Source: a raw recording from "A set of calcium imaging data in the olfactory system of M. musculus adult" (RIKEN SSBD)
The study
The authors use in vivo two-photon calcium imaging in adult mice, from sensory neurons to mitral/tufted cells, to compare activity during nasal airflow (natural breathing, artificial sniffing or continuous flow) and during odors at several dilutions.

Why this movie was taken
It is one recording of that collection, not chosen for what it shows. A tracheotomized mouse expresses GCaMP3 (brighter when calcium rises) in mitral/tufted cells; the structures are inferred to be their dendrites in glomeruli. Odor: benzaldehyde, 1:100 (from the file name). Artificial sniffing, one cycle per 0.6 s (inferred). Stimulus times are not recorded; onset near 55 s is inferred from sampled trials of the series, and the end is unknown. Both panels show the same 509 x 509 µm field (1.99 µm per pixel). Left: fluorescence. Right: dF/F against the mean of 48-53 s; black no change, red to yellow to white increase, blue to cyan decrease. 88 frames, 0.429 s apart, from 39.9 to 77.3 s of 81 s. Three-frame running mean, spatial blur, no motion or bleaching correction, detector offset not subtracted; single sniffs are not resolved and fast flicker may be aliasing.

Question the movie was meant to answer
Does the calcium signal change around the time of the odor, where, in which direction and for how long?

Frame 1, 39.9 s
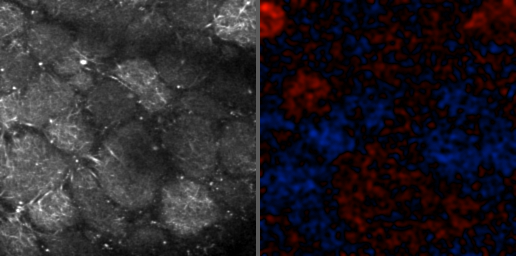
The mitral and tufted cells, output neurons of the olfactory bulb, are at rest here, with uneven ongoing activity and no odor yet expected. Their dendritic tufts, carrying GCaMP3, fill rounded glomeruli, most of them roughly 60 to 170 µm across, packed together with darker seams between them. Fine processes are resolved inside several tufts, and brighter fibers, probably dendrites, run along some borders.

In the mouse bulb generally, each glomerulus collects axons from sensory neurons expressing one odorant receptor and excites its own mitral and tufted cells, while local interneurons inhibit within and between glomeruli. Airflow alone can drive this circuit, because sensory neurons also respond to mechanical stimulation; earlier work found airflow responses in about half of glomeruli [PMC13116878]. The experiment asks how benzaldehyde, added to artificial sniffing, shifts calcium from that baseline: a rise would suggest net excitation, a fall suppression of ongoing firing.

Already, a few whole glomeruli, most strongly one at the field's edge, sit above their 48–53 s level, while neighbors sit slightly below. Because these differences follow glomerular outlines, they probably reflect glomerulus-specific fluctuations in ongoing or sniff-driven input, although focal drift or bleaching could contribute. The fine mottling elsewhere is noise. Resting brightness also differs between glomeruli, but it mixes GCaMP3 expression, depth and calcium, so it does not rank activity.

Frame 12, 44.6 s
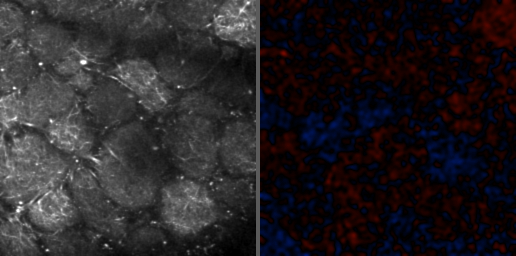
The mitral and tufted cells fire spontaneously, one glomerular patch at a time, before any odor is expected. Between 39.9 and 40.8 s, calcium rose throughout an elongated, dimly labeled patch, perhaps two adjoining tufts, wedged between the large dim glomerulus and a bright smaller one. It stayed high at 41.6 s, faded by 42.9 s and was near baseline by 44.6 s. The large glomerulus beside it did not join, while the bright one rose only weakly.

Such a patch-wide rise suggests that the cells sharing this tuft were excited together, probably by a burst of receptor-neuron input or by excitation spreading among their dendrites. Frame averaging and slow GCaMP3 decay stretch the event, so the firing was probably briefer.

The edge glomerulus that was most active at 39.9 s lost most of its excess within about a second, too fast for bleaching. Any odor response must outlast or exceed these transients.

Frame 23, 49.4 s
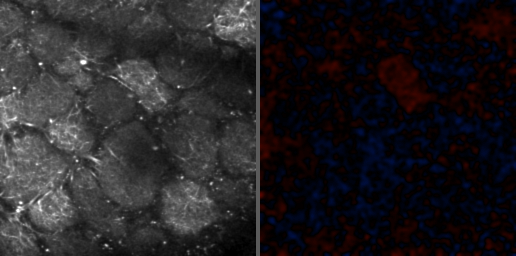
The mitral and tufted cells keep producing brief, separate bursts of activity in individual glomeruli, still before the expected odor. The elongated, dimly labeled patch that fired near 41 s fired again: its calcium was high throughout at 45.5 s, fading by 46.8 s and at or just below baseline by 47.6 s. Its repeated activation as a whole suggests one glomerulus, or two tightly coupled tufts. The bright neighbor rose weakly as the patch faded, perhaps through shared input or spread between them.

Across the large dim glomerulus, which stayed near baseline, another tuft went from slightly below baseline at 44.6 s to clearly above it at 46.3–46.8 s, and was slightly low again by 47.6 s. This staggered order argues against focal movement or one field-wide drive; each glomerulus probably receives its own input bursts, though airflow may contribute.

By 49.4 s a brightly labeled elongated tuft, possibly two glomeruli, is modestly raised. This frame lies within the reference period, so such activity slightly raises that tuft's own baseline.

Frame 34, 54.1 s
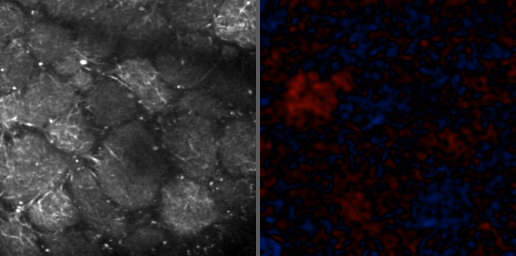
The mitral and tufted cells are still switching activity from glomerulus to glomerulus, and one glomerulus is now more strongly active just before the expected odor. The calcium of this round, moderately labeled tuft was slightly low at 50.2 s and 51.9 s, weakly raised at 52.4–53.2 s, and clearly high across most of its area by 54.1 s. A small tuft beside it also rises, perhaps through shared input. Because most neighbors stay near baseline, this is probably another local input burst; an odor arriving earlier than inferred cannot be excluded, and persistence would help separate the two.

Elsewhere, the brightly labeled elongated tuft lost its rise and dipped by 51.9 s. A large glomerulus near the field's edge was slightly low at 52.4–53.2 s, then returned toward baseline. Such shallow dips could reflect less excitation or local inhibition, but most of these values fall within the reference period, whose average is set to zero, so they do not demonstrate suppression.

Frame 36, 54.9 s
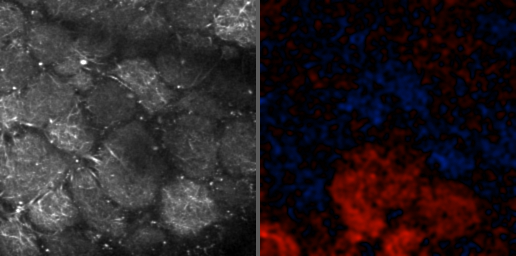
Mitral and tufted cells of several adjoining glomeruli are now activated almost together, unlike the mostly one-glomerulus bursts before. At 54.5 s calcium was at most weakly raised; by 54.9 s it is clearly up across the large dim glomerulus, previously quiet, the elongated patch beside it, the large bright glomerulus that had been slightly low, and two tufts at the field's edge. The smaller bright neighbor and the seam between the active tufts stay near baseline, so this is glomerulus-specific rather than field-wide movement.

The timing fits the inferred odor onset, though frame averaging blurs it by about half a second. The elongated patch and one of the edge tufts also lead the rise near 55 s in two other benzaldehyde recordings of this field, so a chance spontaneous burst is unlikely. Benzaldehyde probably excites several receptor types at this concentration, driving their glomeruli in parallel, although an airflow change at the valve switch could also start these cells.

The round tuft active at 54.1 s has returned to baseline, supporting a local burst. The brightly labeled elongated tuft and parts of its neighbors are slightly low, possibly early suppression, but no deeper than earlier dips.

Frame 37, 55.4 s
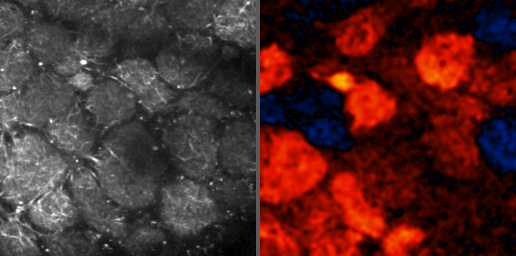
Benzaldehyde has very probably reached the bulb. Within one frame, mitral and tufted cells of at least eight glomeruli across the field raise their calcium together, more strongly and widely than in any earlier burst. A small tuft rises most, enough to brighten visibly in raw fluorescence, and the round glomerulus beside it, the large one at the opposite edge of the silent zone and several distant ones join. This scattered pattern fits parallel input from several receptor types; averaging probably still understates the rise.

At the same time, calcium falls slightly below baseline in a cluster between active glomeruli and in two glomeruli at the field's edge. The dips follow tuft outlines, suggesting interneuron inhibition or lost sniff-driven excitation, but they are shallow and must persist to count.

The glomeruli that rose first now diverge. Calcium in the elongated patch about doubles, the large dim glomerulus holds its weak rise, and the large bright glomerulus begins to fade, so its excitation was probably a brief onset response. The brightly labeled elongated tuft is no longer low but slightly raised, which weakens the early suppression suggested there.

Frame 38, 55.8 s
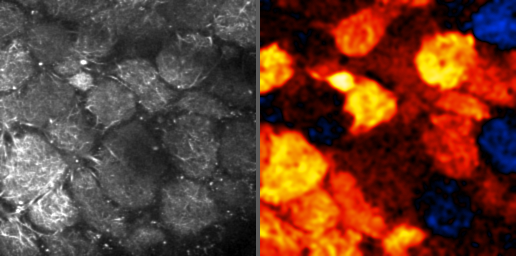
The mitral and tufted cells are responding more strongly in the same glomeruli, so benzaldehyde drive is still building and GCaMP3 is accumulating signal. The small tuft remains strongest, and the round glomerulus beside it and the large distant ones climb together, several visibly brighter in raw fluorescence. A flattened tuft and its larger neighbor, weak at 55.4 s, are now clearly active; their receptors probably bind the odor less well or their cells integrate input longer. The elongated patch barely gains, suggesting a different time course.

Calcium stays below baseline in the two edge glomeruli and deepens in one, strengthening the case for suppression there, by interneurons or through lost sniff-driven input. The large bright glomerulus raised at 54.9 s has now dropped below baseline, fitting brief excitation followed by inhibition, though its rise may have been spontaneous. The cluster between active glomeruli has mostly returned to baseline, so its dip was transient or is now masked by out-of-focus signal from active neighbors.

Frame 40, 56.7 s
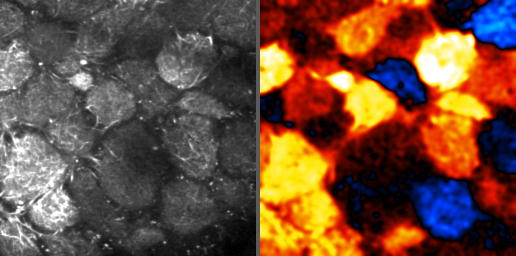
Benzaldehyde is now driving the mitral and tufted cells in opposite directions: excited glomeruli mostly climb while others lose ongoing activity. The large round glomerulus across the field catches up with the small tuft that led, which peaked at about 56.2 s, and the flattened tuft keeps climbing. The round glomerulus beside the small tuft also peaked at 56.2 s and has eased slightly, so response timing differs between glomeruli.

The brightly labeled elongated tuft, squeezed between two strongly active glomeruli, fell from above to clearly below baseline, visibly dimming in raw fluorescence. The large bright glomerulus sinks further. Because spillover from active neighbors would raise their signal, these cells have probably lost sniff-driven or spontaneous firing, through interneuron inhibition or weaker receptor input; in other mouse work, suppressed mitral/tufted calcium was nearly always matched by reduced glutamate input [PMC8059884]. One edge glomerulus deepens to about 30% below baseline, while the other stays shallowly low, a few percent down, so suppression differs in depth as excitation does.

The elongated patch has decayed to baseline, so its onset excitation was brief.

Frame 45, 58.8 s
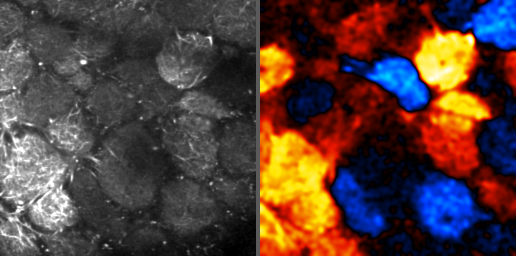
The benzaldehyde response is separating into transient, sustained and delayed excitation, while suppression deepens. In the small tuft that led the response, calcium falls steeply from its peak to near baseline by 58.8 s, a tuft at the field's edge that was among the first to rise drops just below baseline, and the round glomerulus beside the small tuft falls steadily to only slightly raised. The large round glomerulus across the field, the flattened tuft and the large glomeruli near the opposite edge stay strongly active, easing only modestly. A smaller bright tuft beside those large ones, slightly low at 55.4 s, rises late and holds about 20% above baseline. Odor is therefore probably still present, with receptor adaptation or interneuron feedback quieting the transient responders, although odor loss with slower clearance from sensitive receptors could look similar.

Calcium in the suppressed elongated tuft drops further until about 57.5 s, then stays low; the large suppressed glomerulus also holds. The elongated patch slips below baseline from 57.1 s and remains there, so it does not simply resemble its earlier bursts: excitation followed by inhibition, or lost background input, fits better. A weakly excited glomerulus near the small tuft also turns slightly negative.

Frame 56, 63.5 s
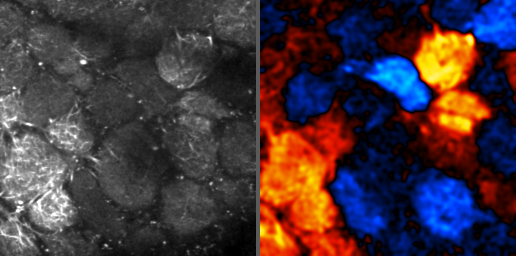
Benzaldehyde excitation is now waning in most glomeruli, each at its own rate, while suppression persists. The large round glomerulus stays strongly active, as do the flattened tuft and the large glomeruli across the field, which decline gradually. One edge glomerulus falls steadily from strongly to weakly raised. The flattened tuft's larger neighbor sinks toward baseline except for a band beside the flattened tuft; calcium in that band instead climbs slightly, so it is probably a separate glomerulus. In other work, mitral cells under a 40 s odor likewise adapt, hold or increase their responses [PMC5719977]. Without a synchronous collapse, receptor adaptation or local inhibition with odor still present fits best, but staggered offset cannot be excluded.

The suppressed elongated tuft, large glomerulus and elongated patch hold below baseline for five seconds, longer than any resting dip, supporting sustained loss of firing. The glomerulus that had just turned negative deepens, and two weakly excited ones slip slightly below baseline; bleaching may contribute to such shallow drops. In one, a single curved process stays raised until about 61.8 s, perhaps a dendrite of a longer-firing cell.

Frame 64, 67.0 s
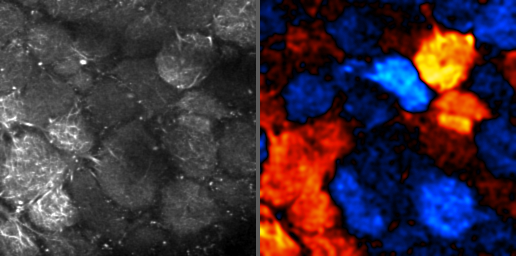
The mitral and tufted cells are still in a slowly relaxing benzaldehyde response about 12 s after its apparent onset. Calcium declines gradually in the large, brightly labeled glomeruli and the flattened tuft, but only slightly in the large round glomerulus, while the smaller bright tuft beside the large ones roughly holds its modest rise. The band below the flattened tuft fades less than the tuft itself, supporting a separate glomerulus. With no shared collapse, odor is probably still present and receptor adaptation or local inhibition is reducing the drive, though slow clearance with staggered offset remains possible.

Suppression holds in the elongated tuft, the large glomerulus and the elongated patch, so their loss of firing now spans about ten seconds. One deeply suppressed edge glomerulus has partly recovered, which bleaching cannot explain; its inhibition may be weakening or its sniff-driven input returning. Elsewhere, a few weakly negative glomeruli deepen slightly, where a bleaching contribution remains possible.

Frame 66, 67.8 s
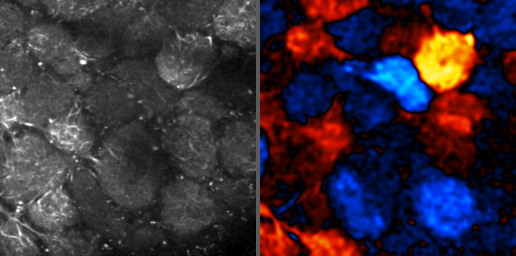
Benzaldehyde drive is very probably ending: excitation now drops in several separate glomeruli at once, the shared collapse missing until now. From 67.0 to 67.8 s, calcium in the two large, brightly labeled glomeruli falls to near baseline, dimming them in raw fluorescence, while the flattened tuft and its band drop together. Given frame averaging and GCaMP3 decay, firing probably fell more abruptly than the signal. The same glomeruli collapse within a second of this time in two other benzaldehyde recordings of this field, which points to a timed stimulus change; a network-wide wave of inhibition would have to be locked to it as well.

The large round glomerulus does not fall but rises slightly, perhaps because its receptors are sensitive enough to respond to lingering odor, or because it is released from inhibition. A moderately labeled tuft and a glomerulus at the field's edge also rise. Both do so in the other recordings too, so these are probably offset responses, through release from inhibition or returning sniff-driven input, rather than chance bursts.

The elongated tuft, large glomerulus and elongated patch remain suppressed, so their recovery does not follow the fall in excitation immediately. The weakly suppressed edge glomerulus does return to baseline and the deeply suppressed one keeps recovering, which bleaching cannot explain.

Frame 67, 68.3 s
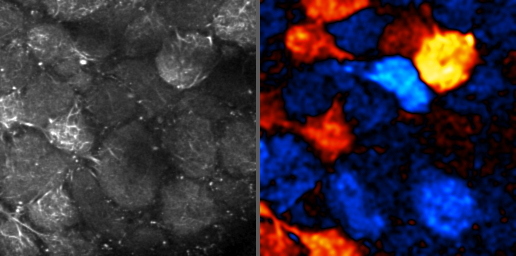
Benzaldehyde excitation keeps collapsing in the same glomeruli, strengthening the case for odor offset. The flattened tuft falls from raised to slightly below baseline, and the separate band beside it nearly disappears as the region below fades further. A large, brightly labeled glomerulus at the field's edge does not stop at baseline: it sinks about 10% below it across its area and dims in raw fluorescence. Bleaching is too slow to explain this drop. The mitral and tufted cells there probably lost odor drive and now either receive weaker sniff-driven input from adapted receptor neurons or are inhibited by interneurons.

The large round glomerulus rises a little further, and the smaller bright tuft strengthens while its large neighbor collapses. Offset is therefore glomerulus-specific, as with lingering odor on sensitive receptors or release from inhibition. The elongated tuft beside the round glomerulus, the large suppressed glomerulus and the elongated patch remain low, but the once deeply suppressed edge glomerulus keeps returning toward baseline. Its ongoing firing thus recovers as the odor drive ends, unlike theirs.

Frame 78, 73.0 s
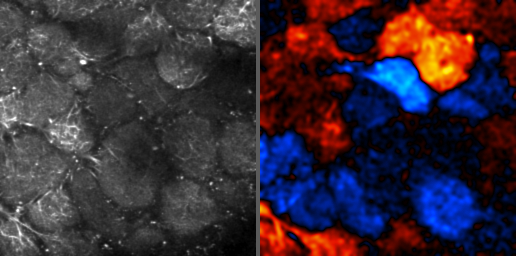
After the probable benzaldehyde offset, the mitral and tufted cells do not simply return to rest; some glomeruli become active as others relax. The moderately labeled tuft touching the large round glomerulus climbs from weakly raised at 68.3 s to strongly raised by 70.0 s, brightens in raw fluorescence and stays high to 73.0 s. It does the same after the collapse in two other recordings of this field, so this is a late response to the stimulus rather than chance: release from inhibition or rebounding sniff-driven input. The small tuft that led the odor response and an edge glomerulus that the odor never excited also begin to rise from below baseline.

The round glomerulus finally declines, slowly, fitting lingering odor or sustained firing; the smaller bright tuft also fades. The deeply suppressed edge glomerulus is back at baseline by about 69 s and then slightly above it, as are several shallowly negative ones, which bleaching cannot explain. Their ongoing firing has probably returned.

The elongated tuft, the large glomerulus and the elongated patch remain suppressed. The formerly excited flattened tuft deepens below baseline, its large counterpart across the field stays low, and the small bright glomerulus beside the patch joins them. Suppression thus probably outlasts the odor drive here, through lasting inhibition or weakened airflow input.

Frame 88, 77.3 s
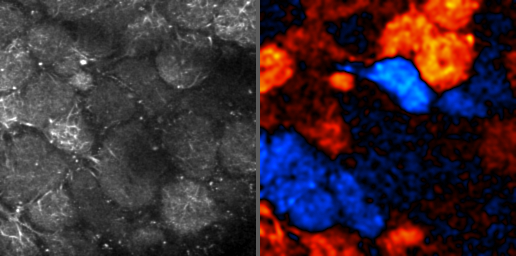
Suppression now lifts in a second strongly suppressed glomerulus while others stay low, so the bulb recovers glomerulus by glomerulus. Calcium in the large glomerulus, low since about 56 s, climbs from 73.0 s to near baseline by 77.3 s, and its dendrites brighten in raw fluorescence, which bleaching cannot explain. Its mitral and tufted cells probably regain sniff-driven or ongoing firing, as receptor input recovers or inhibition wanes. The elongated tuft stays more than 30% below baseline after about 20 s, and suppression deepens across the formerly excited large glomerulus and its small bright neighbor beside the elongated patch.

New excitation also builds: a round edge glomerulus, the small tuft that led the odor response, an early-rising tuft at another edge and a glomerulus touching the large round one rise over several seconds and stay high. The same glomeruli rise late in two other recordings of this field, although the small tuft only regains baseline in one, so this is probably rebound or returning airflow input timed by the stimulus, not coincident spontaneous bursts.

The large round glomerulus declines only slightly. Overall, benzaldehyde very probably produced bidirectional changes from about 55 s, lasting seconds to more than 20 s, with rest not restored here.

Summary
Each glomerulus passes receptor-neuron input to its own mitral and tufted cells, while local interneurons limit their firing. Before odor (39.9–54.5 s), individual glomeruli produced brief calcium bursts, including two in the elongated patch near 41 and 45.5 s. At 54.9 s several adjoining glomeruli rose together, and by 55.4 s at least eight across the field were excited, fitting benzaldehyde arrival.

By 56.7 s excitation was strong and widespread, while the elongated tuft, a large bright glomerulus and one at the edge fell below baseline. Some excitation, as in the small leading tuft, faded by about 58.8 s; one smaller bright tuft rose late and held. The large round glomerulus and several others stayed active for over 10 s, with adaptation or inhibition probably shaping their decline. A shared fall at 67.0–68.3 s very probably marks odor offset, when the suppressed edge glomerulus also recovered and other glomeruli switched on. Rest did not return: by 77.3 s some glomeruli were newly raised, some excited ones had become suppressed, and the elongated tuft remained low.

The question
Largely. Calcium clearly changes around the expected odor time, in both directions and by glomerulus. Excitation across the field starts between 54.9 and 55.4 s and is strong at 56.7 s; it lasts 3–4 s in the small tuft, about 12–13 s in large glomeruli near one edge, and over 20 s in the large round one. Suppression lasts about 13 s in the edge glomerulus, about 20 s in the large glomerulus, which recovers by 77.3 s, and longer than the movie in the elongated tuft. The frames at 39.9, 56.7, 67.8 and 77.3 s show this. Two other benzaldehyde recordings of this field show the same onset, the same collapse about 12 s later and the same late risers, so the response is very probably locked to the stimulus. Without an odor record or a blank trial, odor cannot be separated from an airflow change, and the source of suppression is not identified; in other mouse work, suppression usually came with reduced glutamate input [PMC8059884]. Bleaching limits only shallow decreases.

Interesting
1. The elongated patch and large bright glomerulus rose at 54.9 s, before the main response, then became suppressed. This could be brief receptor drive overtaken by inhibition or by loss of background input. Confidence is moderate for the patch, whose rise and reversal recur in the two other recordings although it also burst spontaneously here, and lower for the large bright glomerulus, whose early rise is weaker there. An odor-onset record and GABA receptor block would test it.

2. Strongly excited glomeruli, including the large one, its bright smaller neighbor and the flattened tuft, fell below baseline within a few seconds of the collapse and were still low at 77.3 s, as in the other recordings. The swing is clear; its cause, perhaps lasting inhibition or adapted receptor neurons responding less to airflow, is uncertain. Imaging receptor axons alongside mitral and tufted cells, and stopping airflow after odor, would separate these.

3. The small leading tuft and a round edge glomerulus, both excited early, are raised again at 77.3 s, alongside a glomerulus the odor never excited. The round and never-excited glomeruli end raised in both other recordings; the small tuft rises late in both but ends above baseline in only one. Rebound or returning airflow drive therefore fits better than spontaneous bursts. Confidence in a link to the stimulus is high, in the mechanism low. Blank controls and longer recordings would help.

